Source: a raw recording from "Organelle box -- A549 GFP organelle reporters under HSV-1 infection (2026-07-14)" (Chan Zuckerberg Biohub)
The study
Live A549 human lung adenocarcinoma cells, each well carrying one GFP-tagged organelle marker, are left uninfected or infected with mCherry-tagged herpes simplex virus 1 (HSV-1) at MOI 3 and imaged on a spinning-disk confocal every 3 h.

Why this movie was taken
It is one of 32 infected fields (wells C6, D6) filmed with this marker; 17 uninfected fields (wells A6, B6) are the control. The collection pairs organelle reporters with label-free, viral and nuclear images; this field was not chosen for what it shows. Top left: GFP-tagged ATP1B3, a plasma membrane marker, as a maximum projection that may not span the cells' whole depth. Top right: label-free phase, one plane. Bottom left: the virus's mCherry, which fills infected cells, one plane. Bottom right: Hoechst (DNA), one plane. Six frames, at 0, 3, 6, 9, 12 and 15 h after virus was added; 0.351 µm per pixel. Cells can move, divide or detach unseen between frames. Fluorescence is reduced in size and shown at fixed contrast with gamma 0.7; the brightest parts can saturate. Bleaching, drift and focus are not corrected. Fields of one well may overlap.

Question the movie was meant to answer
Over 15 h after virus is added, do the plasma membrane marker, cell shape, viral mCherry and nuclei change, and if so when and in which cells?

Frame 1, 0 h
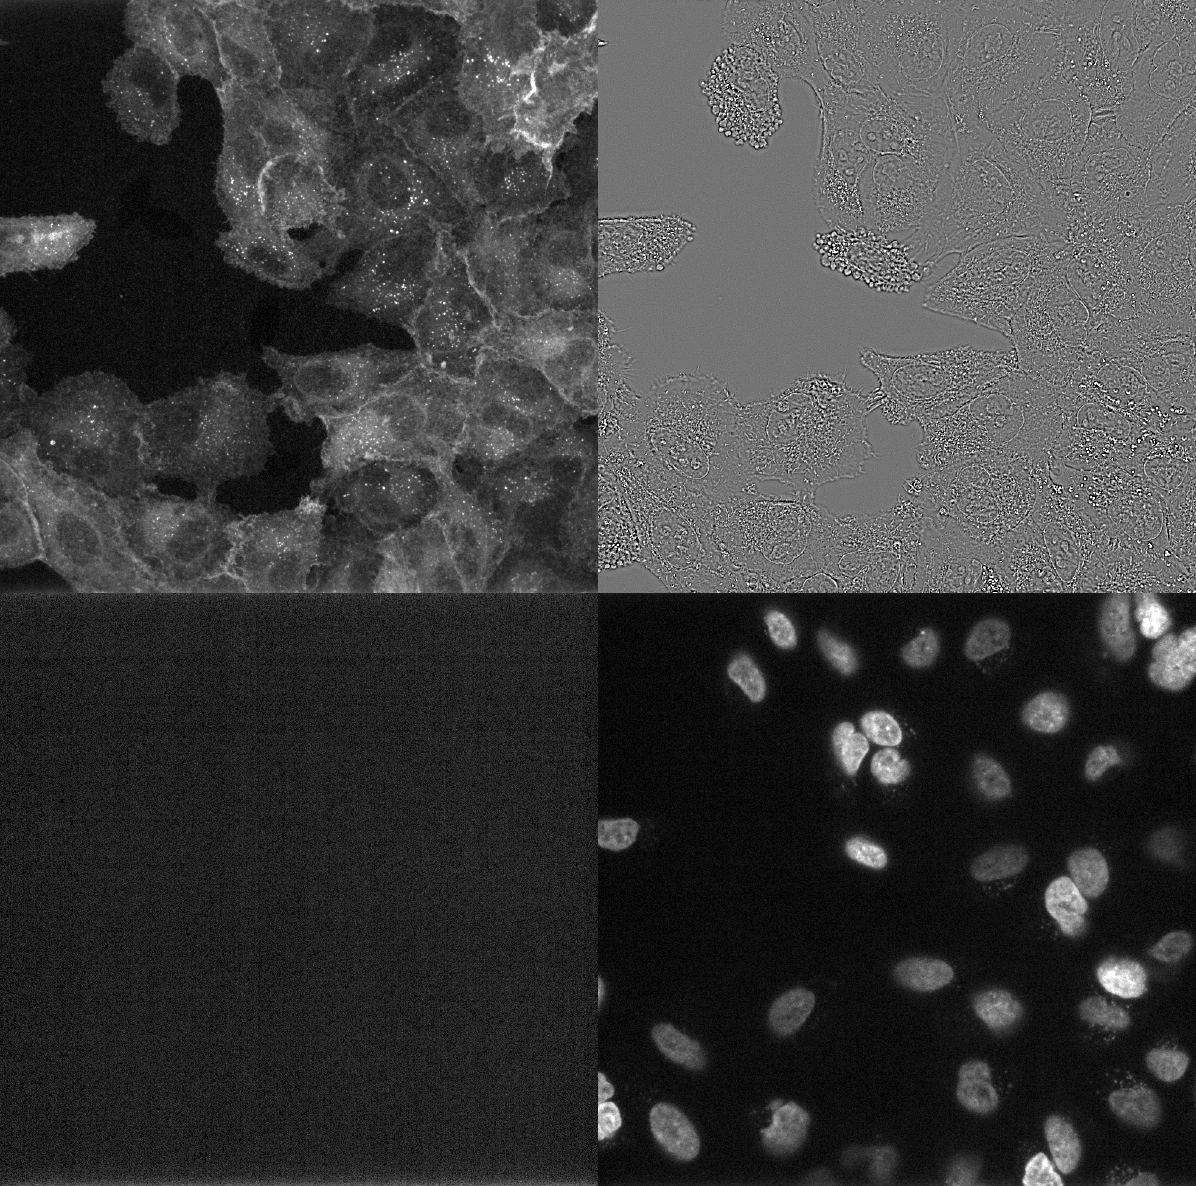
A549 cells are epithelial-like lung carcinoma cells that grow as a spread, adherent sheet. ATP1B3 is the β3 subunit of the Na⁺/K⁺-ATPase: it helps the catalytic α subunit fold and reach the surface, where the pump exports sodium and imports potassium. From other work, HSV-1 fuses with a cell membrane, sends its capsid to a nuclear pore and copies its DNA in the nucleus, displacing host chromatin. Its later glycoproteins and cytoskeletal effects can make cells round up or fuse. The experiment asks whether surface, shape and nuclei change as viral mCherry appears, though mCherry reports expression rather than entry.

At 0 h the cells show no detectable viral expression, with mCherry at background, so this is effectively the starting state. Most cells lie flat around a cell-free gap. ATP1B3 outlines their edges, is strongest at some cell contacts and folded or overlapping membranes, and also marks scattered internal puncta, probably endosomes, lysosomes or secretory carriers. Nuclei are mostly smooth ovals with textured chromatin, though some are lobed or notched. A few cells beside the gap are already packed with refractile granules or vesicles, so that appearance, and irregular nuclei, cannot by themselves be read later as signs of infection.

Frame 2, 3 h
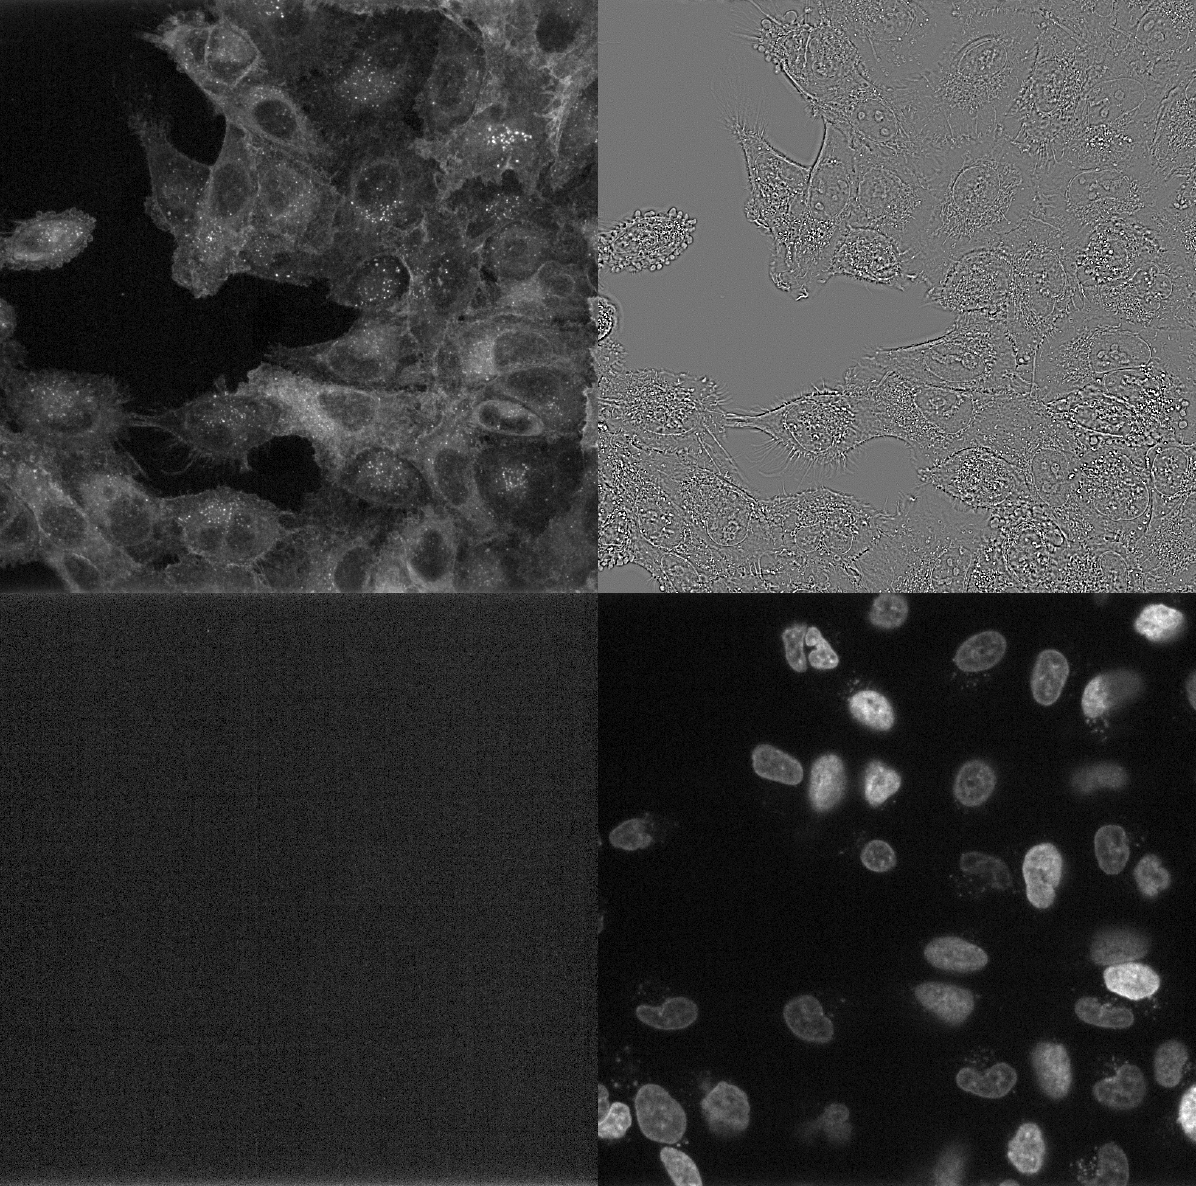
The cells spend these 3 h rearranging, with no detectable viral expression: mCherry is still at background in every cell. Virus may already be inside, since in other work HSV-1 reaches the nucleus within an hour or two, but early transcripts and immature or scarce mCherry would go unseen here.

Cells bordering the gap change most. One in the lower sheet narrows from a broad, flat shape, leaving fine fibres around its margin and a thin tether to its neighbour. Another at the upper edge is drawn out with similar fibres. These are probably retraction fibres, left where adhesions hold as the edge pulls back. Ordinary migration could explain this as well as early infection.

ATP1B3 still marks edges and puncta, but the bright folds at the upper right have thinned, perhaps as overlapping cells separated. Several nuclei show clearer rims and dark, nucleolus-like areas. In a single Hoechst plane, a focus change could produce this, so it is not yet evidence of chromatin displacement.

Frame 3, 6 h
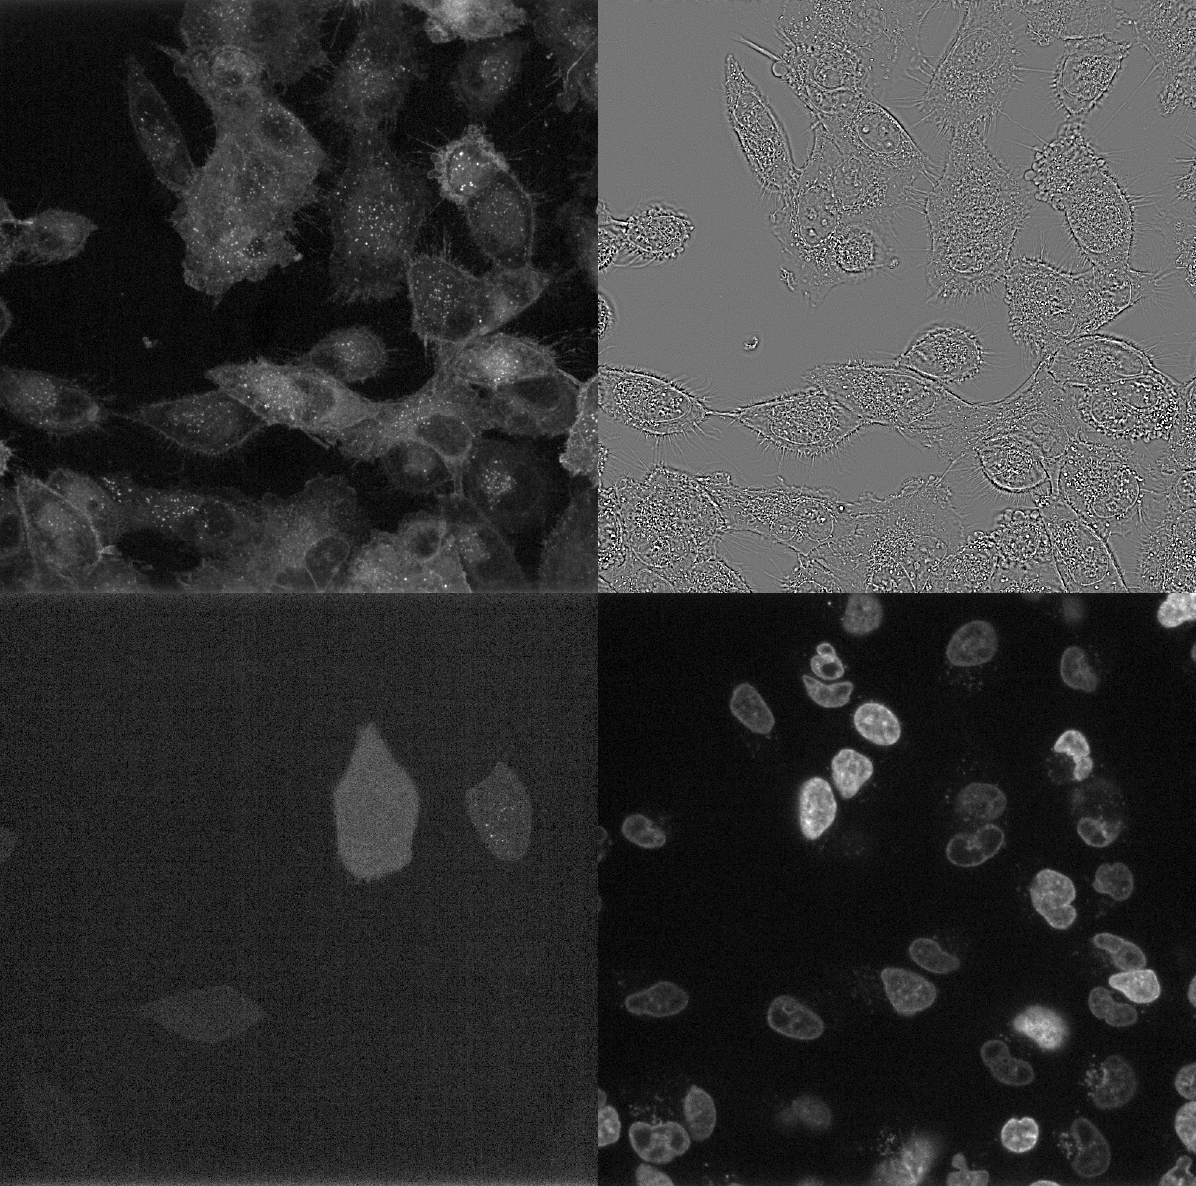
Infected cells have now begun detectable viral gene expression, but unevenly. mCherry fills one spread cell in the upper sheet most strongly, a compact neighbour more weakly, and is only just visible in a few others, while most cells remain at background. This probably reflects differences in genome dose and in how quickly each nucleus starts transcription.

The brightest expresser is probably a small syncytium. At 0 and 3 h two cells lay here, each with one nucleus about 30 µm from the other and with separate outlines; now one cell holds two touching nuclei, with mCherry even across both and no ATP1B3 border between them. That fits virus-driven fusion, which pools contents, although fusion itself fell between frames and close overlap is possible. One nucleus has a chromatin rim and darker interior, which fits viral replication compartments, but mCherry-negative nuclei look similar.

The sheet is also pulling apart: cells narrow, gaps open, and ATP1B3-lined fibres, probably retraction fibres, bristle from their margins. The tethered cell that had narrowed by 3 h is now faintly mCherry-positive, so its retraction preceded visible expression. Many mCherry-negative cells retract too. Uninfected sheets close their gaps over these hours, so infection still below detection is likelier than general stress.

ATP1B3 persists at edges and puncta but has dimmed across the field to a little over half its 0 h level.

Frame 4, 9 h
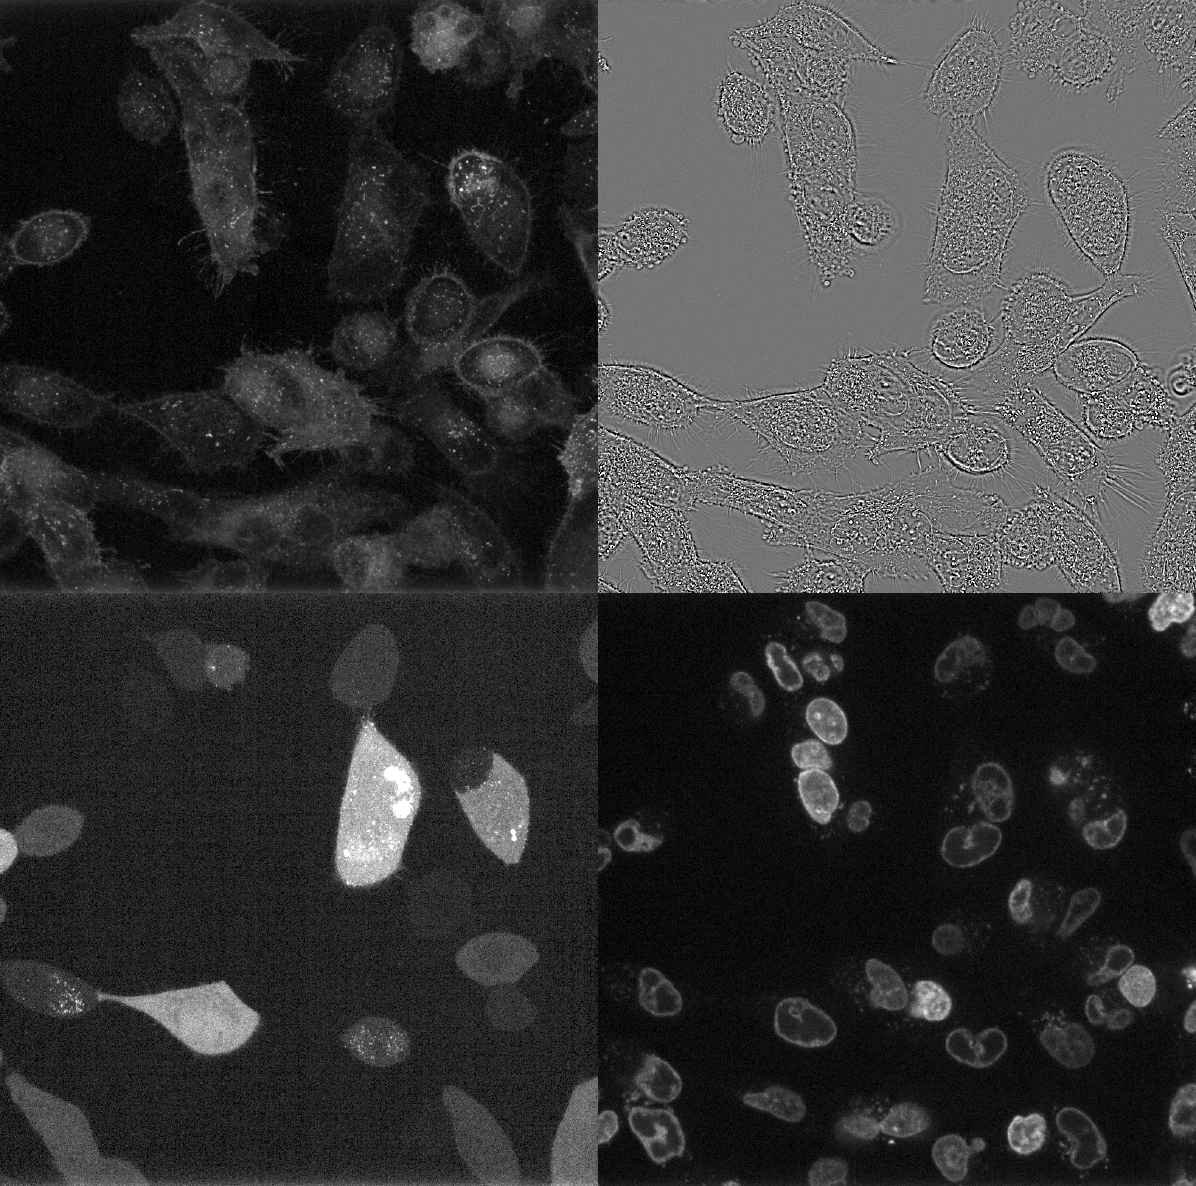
Viral gene expression has risen sharply in the first infected cells and become detectable in many more. mCherry is far stronger in the spread expresser and the tethered cell, while several others are weakly positive or contain puncta; roughly four in ten nuclei in the plane now sit in clearly positive cells. Infection is therefore progressing asynchronously. mCherry drops abruptly along the tether and between touching cells, which argues against open fusion at those contacts, unlike the shared cytoplasm of the binucleate spread expresser.

In that brightest expresser, dense mCherry patches overlap one of its two nuclei. They may be nuclear accumulations of the tagged product, though cytoplasmic aggregates lying over the nucleus are possible. The tethered cell's nucleus is now larger, from about 250 to 320 µm², with a chromatin rim and dark interior, while some mCherry-negative nuclei in the upper sheet stay filled. This strengthens the case for viral replication compartments pushing chromatin outward.

Cells continue to narrow or round up, including mCherry-negative ones, so retraction still does not require visible expression. ATP1B3 forms clear rims on several rounded cells but keeps dimming, to about a third of its starting level within cells. Uninfected fields lose far less, so bleaching alone does not explain it; falling host synthesis or surface turnover could. The brightest expresser stays fairly flat.

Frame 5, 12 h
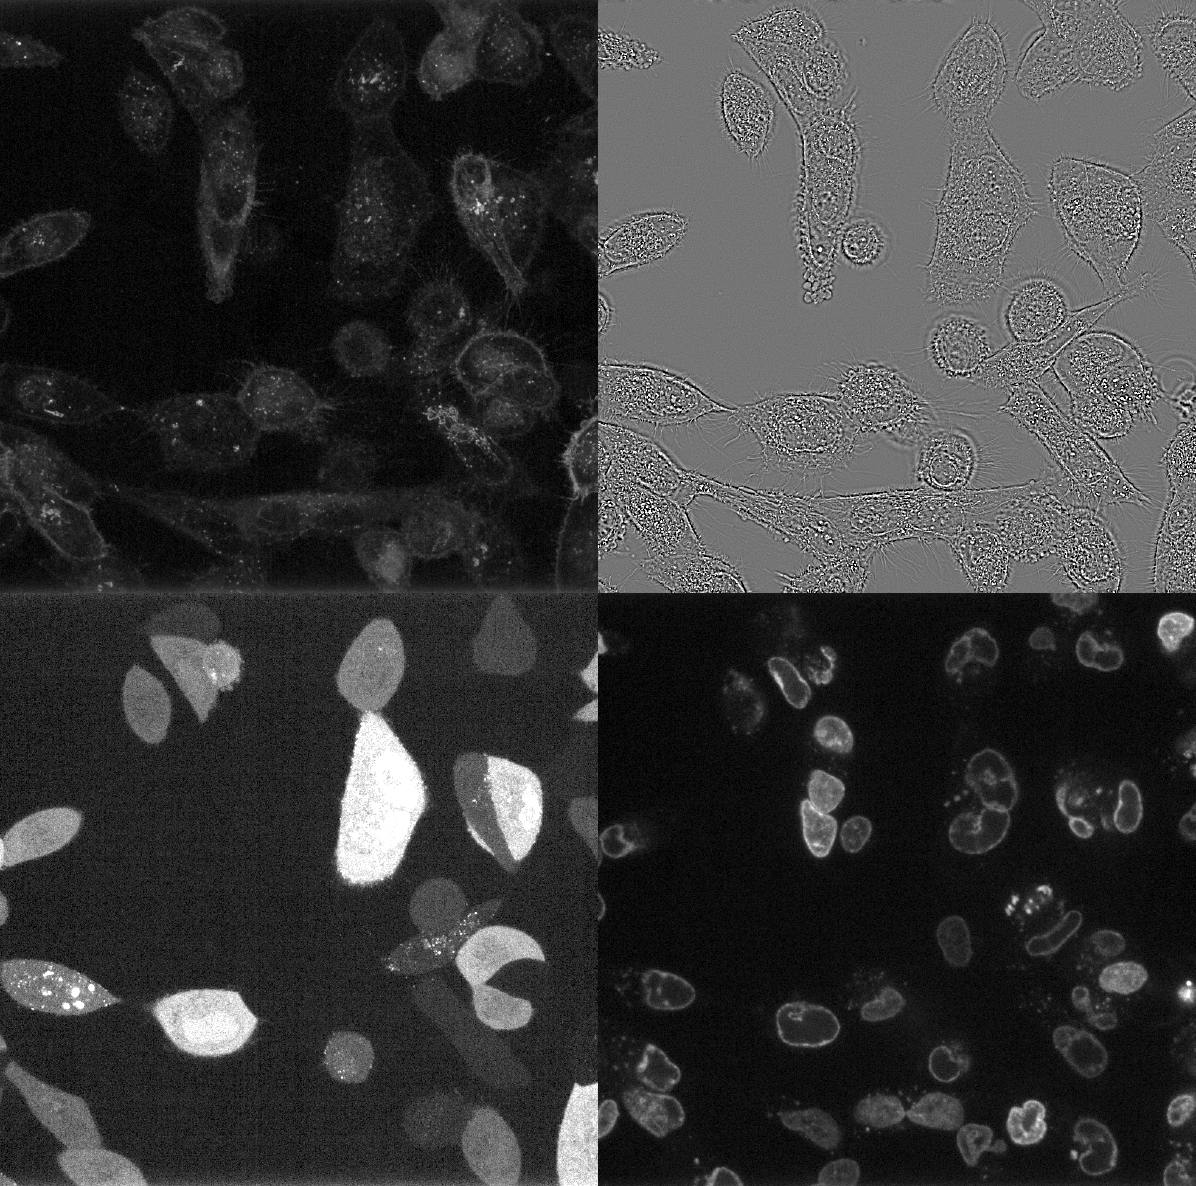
Viral expression is now widespread, with early expressers still far ahead: the spread cell nears saturation, and many weak or negative cells at 9 h are clearly mCherry-positive. The tethered cell has drawn in its mCherry-filled tail and become compact. Its rimmed, dark-centred nucleus now coincides with a brighter mCherry zone, so tagged product has probably accumulated there, consistent with advanced viral replication, though greater thickness over the nucleus could add signal. Its neighbour's puncta have been replaced by larger mCherry bodies, perhaps aggregates or lysosomal deposits.

Cells also pack together without visibly mixing contents. One rounded cluster looks almost like a single cell in phase, yet positive cells curve around a negative one with sharp borders, arguing against open fusion there.

ATP1B3 still outlines rounded cells but has fallen to about a quarter of its starting level within cells, leaving coarser internal clusters more prominent. Retraction continues even in mCherry-negative cells, one ending in bleb-like swellings. Inside a weakly positive rounded cell the nucleus, a bright crescent at 9 h, has become separate clumps of dense DNA. That suggests apoptosis-like breakdown, though abnormal mitotic-like condensation is possible.

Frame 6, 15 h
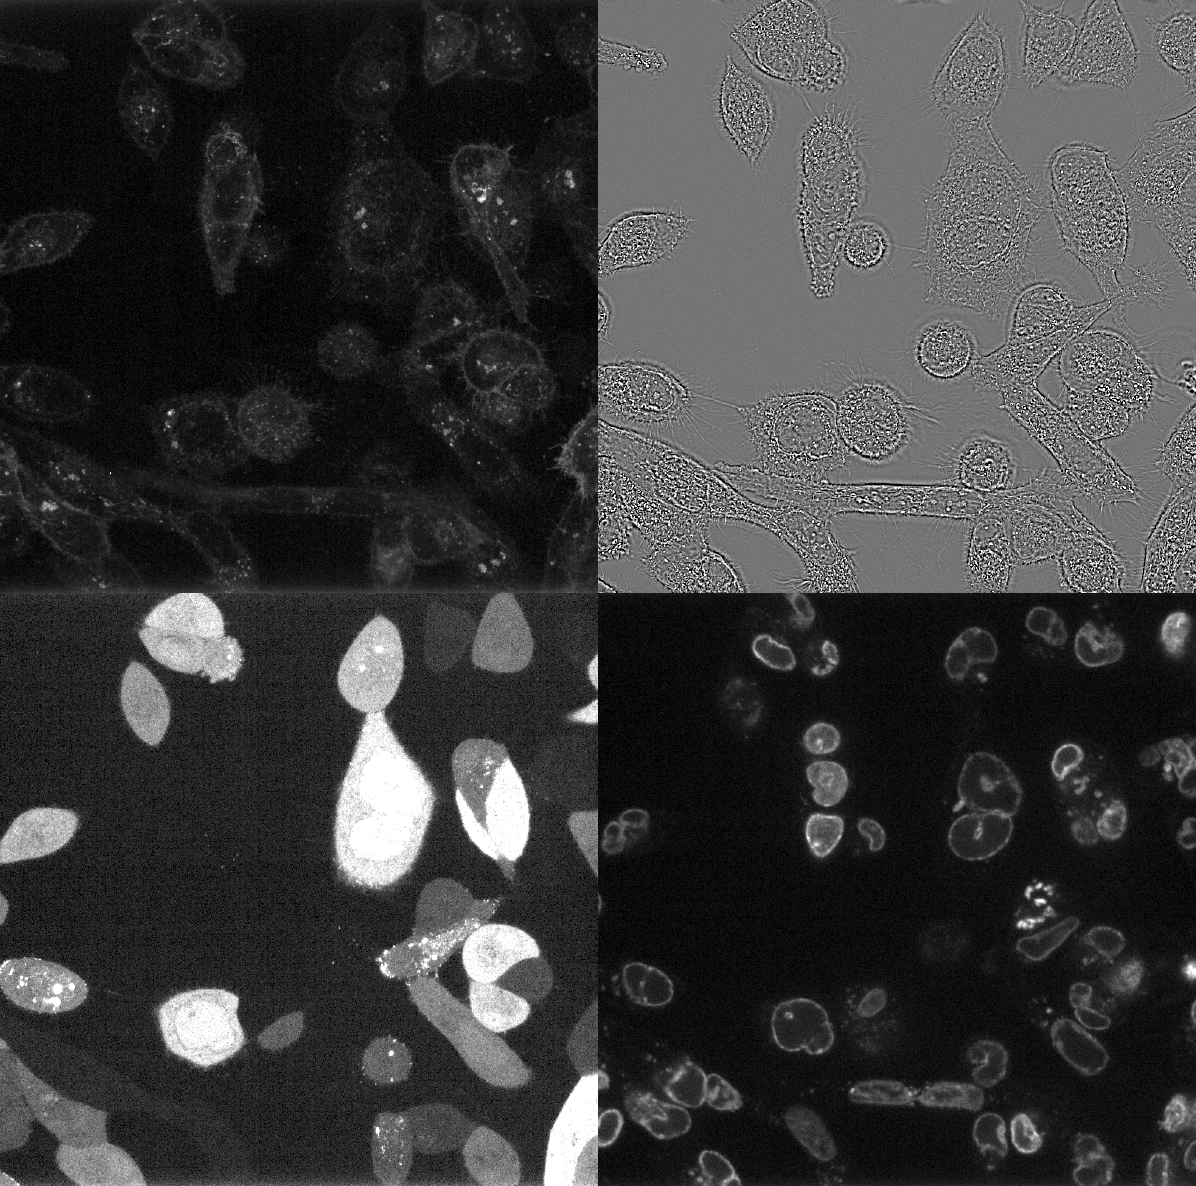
Infection has reached a late, still asynchronous stage. The spread early expresser has two enlarged nuclei with thin chromatin rims, and mCherry now clearly concentrates over both. The tethered cell shows the same pairing, strengthening the case for tagged product accumulating in nuclei remodelled by replication compartments. Later cells are catching up: the dim upper member of the upper-left cluster, the elongated cell below the rounded cluster and that cluster's formerly negative cell all brighten. Their borders remain sharp, so open fusion is still unlikely there.

The clumped DNA inside the weakly positive rounded cell has become brighter and regrouped. With the cell still intact, this suggests apoptosis-like nuclear breakdown without strong viral expression, though mitotic-like condensation is not excluded.

The mCherry-negative column has shortened and separated from the cluster above, leaving a thin strand. Its three nuclei remain filled rather than rimmed, so these cells may be uninfected or blocked early, yet they retract. Because uninfected fields stay confluent, signals or pulling from infected neighbours, or undetected infection, are likelier than general stress.

ATP1B3 persists at edges but at about a fifth of its starting level within cells, the column dimming less than strong expressers. Some cells hold coarser internal clusters, perhaps endocytosed or poorly trafficked protein, which are scarce in uninfected fields.

